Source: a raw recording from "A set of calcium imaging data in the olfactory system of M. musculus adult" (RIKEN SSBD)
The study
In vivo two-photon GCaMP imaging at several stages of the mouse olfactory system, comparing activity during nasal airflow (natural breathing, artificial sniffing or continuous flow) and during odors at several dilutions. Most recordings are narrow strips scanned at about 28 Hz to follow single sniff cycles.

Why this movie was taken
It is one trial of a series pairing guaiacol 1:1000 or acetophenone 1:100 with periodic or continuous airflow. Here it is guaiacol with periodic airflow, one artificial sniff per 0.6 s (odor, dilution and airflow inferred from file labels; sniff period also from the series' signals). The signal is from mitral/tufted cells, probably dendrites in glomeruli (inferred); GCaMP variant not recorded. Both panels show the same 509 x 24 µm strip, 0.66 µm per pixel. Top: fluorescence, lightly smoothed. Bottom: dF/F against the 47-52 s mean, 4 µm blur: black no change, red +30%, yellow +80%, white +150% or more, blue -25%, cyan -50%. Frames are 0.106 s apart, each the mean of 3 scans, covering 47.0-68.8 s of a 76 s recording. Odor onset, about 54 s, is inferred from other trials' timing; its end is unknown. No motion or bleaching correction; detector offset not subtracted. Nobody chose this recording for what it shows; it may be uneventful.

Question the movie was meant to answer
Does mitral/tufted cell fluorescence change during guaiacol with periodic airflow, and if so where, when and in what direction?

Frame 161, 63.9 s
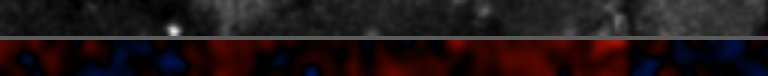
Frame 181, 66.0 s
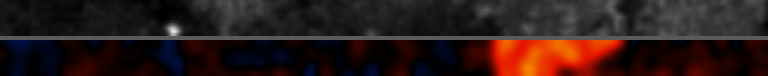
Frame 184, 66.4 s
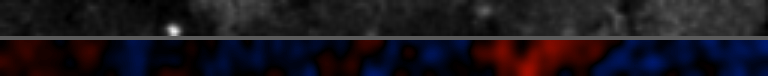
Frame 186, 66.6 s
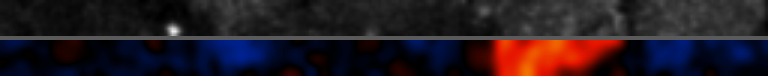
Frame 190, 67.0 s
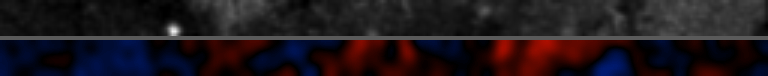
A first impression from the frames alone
The neighbouring strongly driven glomerulus falls silent and loses its airflow rhythm while its neighbour becomes hyper-responsive. Seen: the wide zone had a guaiacol response as strong as its neighbour's, yet it decays smoothly and then stays at or slightly below baseline without clear sniff pulses. Both flanks and the zone beyond the seam keep cycling. By 68.2 s much of it is slightly negative. The notes report the loss in a second guaiacol trial. Inference: equal strong activation left opposite after-states in adjacent glomeruli. Known: many olfactory sensory neurons respond to both odor and pressure, so adapted sensory input could remove both. Lasting periglomerular inhibition, or inhibition from the bursting neighbour, are alternatives, although the loss appears to precede the growing bursts.

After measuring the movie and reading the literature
Odor temporarily erases one glomerulus's airflow rhythm
In both guaiacol trials with pulsed airflow that were examined, one glomerulus-like patch of the mouse olfactory bulb stopped following the airflow pulses after the odor, until the movie ended about five seconds later, while all four other measured patches kept following them.

Three things limit this finding: its cause cannot be tested from these movies, they end before recovery, and they seem to show one field in one animal.

Mitral/tufted dendrites in this strip pulse with each artificial sniff before odor, in 5 of 5 measured zones (10-15% of baseline fluorescence). Guaiacol drives two adjoining glomerulus-like zones to nearly eleven times baseline. Their sniff peaks match almost exactly throughout, so the indicator is probably near its ceiling and equal firing is not shown.

After odor the zones part. The wider one decays to baseline (tau about 0.9 s) and its rhythm falls from 0.106 to 0.011, the spectral floor. An added 0.1 test rhythm is recovered, and no 3-s window after odor overlaps any before it. All 15 sub-tiles lose over half. The other 4 of 4 zones keep pulsing in the same frames, and the narrow neighbour's pulses grow to 0.74. Its mean stays within the pre-odor range and slow fluctuations survive, so 'unpaced' fits better than 'silent'.

The loss repeats in the other guaiacol trial (2 of 2). The zone's fast fluctuation falls to 0.34-0.40 of its earlier size in 3 of 3 guaiacol trials, including continuous airflow. Acetophenone is an imperfect control: one trial keeps the rhythm overall but is weak in its last window, the other about halves it. It nearly removes the rhythm from a different zone in 2 of 2 trials, less completely when scaled to that zone's fallen fluorescence.

Scan averaging, baseline normalisation and excerpting act alike before and after, or on all zones, and cannot produce this.

Inferred cause: adaptation of the receptor neurons feeding the glomerulus (about 40%). Glomerular habituation has been traced to the periphery (PMC4585128). Against it, guaiacol peaks barely fall, and acetophenone peaks in the same zone fall about three-fold with only partial loss of rhythm. Inhibition or after-hyperpolarisation within the glomerulus is close behind (about 32%). Inhibition from the neighbour's bursts is less likely because the loss comes first, but weak negative correlations in two trials count for it.

The neighbour need not be hyper-responsive. It pulses after guaiacol under continuous airflow, which suggests residual odor, although another zone shows weak rhythm then too.

The nearest paper opened is PMC4585128. What is new is the loss of airflow rhythm in one glomerulus beside others that keep it. The probable source paper could not be opened.

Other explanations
1. Inhibition or after-hyperpolarisation within the glomerulus after strong firing (about 32%). FOR: drive looks strong up to offset; left after acetophenone falls to about -0.6 and stays there. AGAINST: WIDE stays near baseline mean rather than at the -0.19 of FAR when suppressed during odor, though decaying calcium could mask a dip. Needs pharmacology; not testable.
2. Lingering guaiacol holding WIDE in a tonic state (about 10%). FOR: under continuous airflow NARROW still pulses after guaiacol (0.112 [0.073-0.168], consistency 0.84), suggesting pulsed residual odor. AGAINST: WIDE is at baseline, not raised. AGAINST the residual-odor inference: FAR also shows weak phase consistency then (0.035 [0.019-0.059], 0.74), and NARROW had 0.049 at 1.67 Hz before odor, so some rhythm may persist in 'continuous' flow.
3. Lateral inhibition from NARROW's bursts (about 8%). AGAINST: the loss comes first; FAR, on its other side, keeps its rhythm. FOR: negative zero-lag correlation in Gua_16 (-0.28) and Gua_con13 (-0.40), absent in main (all within 0.1).
4. Indicator or calcium-handling after-effect of near-saturation (about 7%). AGAINST: NARROW reached the same ceiling and pulses at once.
5. Imaging artefact, bleaching or weaker airflow (under 3%).
'Hyper-responsive neighbour' and 'opposite after-states from equal activation': not established, because equality may be a ceiling. In 6 of 6 trials NARROW is higher than WIDE on the first rising frame, though with a +70% threshold it leads in only 3 of 6. It may simply be more sensitive to residual odor.

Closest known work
NEAREST OPENED: PMC4585128 (passages read): 30 s odor habituates later glomerular odor responses for minutes, attributed to peripheral adaptation. Same: after-effect of odor in driven glomeruli, M/T GCaMP. Differs: tests odor responses, not airflow rhythm. LEFT AS NEW: the airflow rhythm and fast fluctuation of one glomerulus vanish after about 6 s of odor while adjacent zones keep theirs (2 of 2 trials).
PMC8059884 (passages read): suppressed M/T calcium mostly mirrors reduced glutamate, possibly OSN adaptation. Differs: no post-odor loss of airflow rhythm in the passages read.
PMC7378796 (passages read): sniff-locking in OSNs and M/T cells. Differs: no post-odor loss in the passages read.
PMC3027679 (passages read): nasal airflow drives respiration-related M/T patterns in rat. Differs: no post-odor loss found.
PMC13116878 (passages read): basal glomerular activity partly airflow-driven; maps 10-14 min after long odor. Differs: slow basal level, no sniff rhythm.
PMC5719977 (passages read): mitral cells adapt to background odor. Differs: not airflow rhythm.
NOT OPENED: PMC3761593 (Patterson 2013, odor afterimage) and PMC4299258 (Connelly 2015, odorant receptors underlie mechanosensitivity); not in the open collection, known by title only.

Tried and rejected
Bleaching, drift, focus, repeated frames: rejected. Rhythm hidden by slow decay or noise: rejected by detrending and signal injection and by non-overlapping 3-s windows. General loss over recording time: rejected, flanks keep the rhythm; acetophenone gives a partial loss in WIDE in one trial and a weak last window in the other, so guaiacol specificity is one of degree. Inhibition timed to the neighbour's bursts: disfavoured, not excluded. Active suppression below baseline: not supported. Equal activation: not supported as a claim about firing, because of the shared ceiling. Recovery to 76 s: not testable.

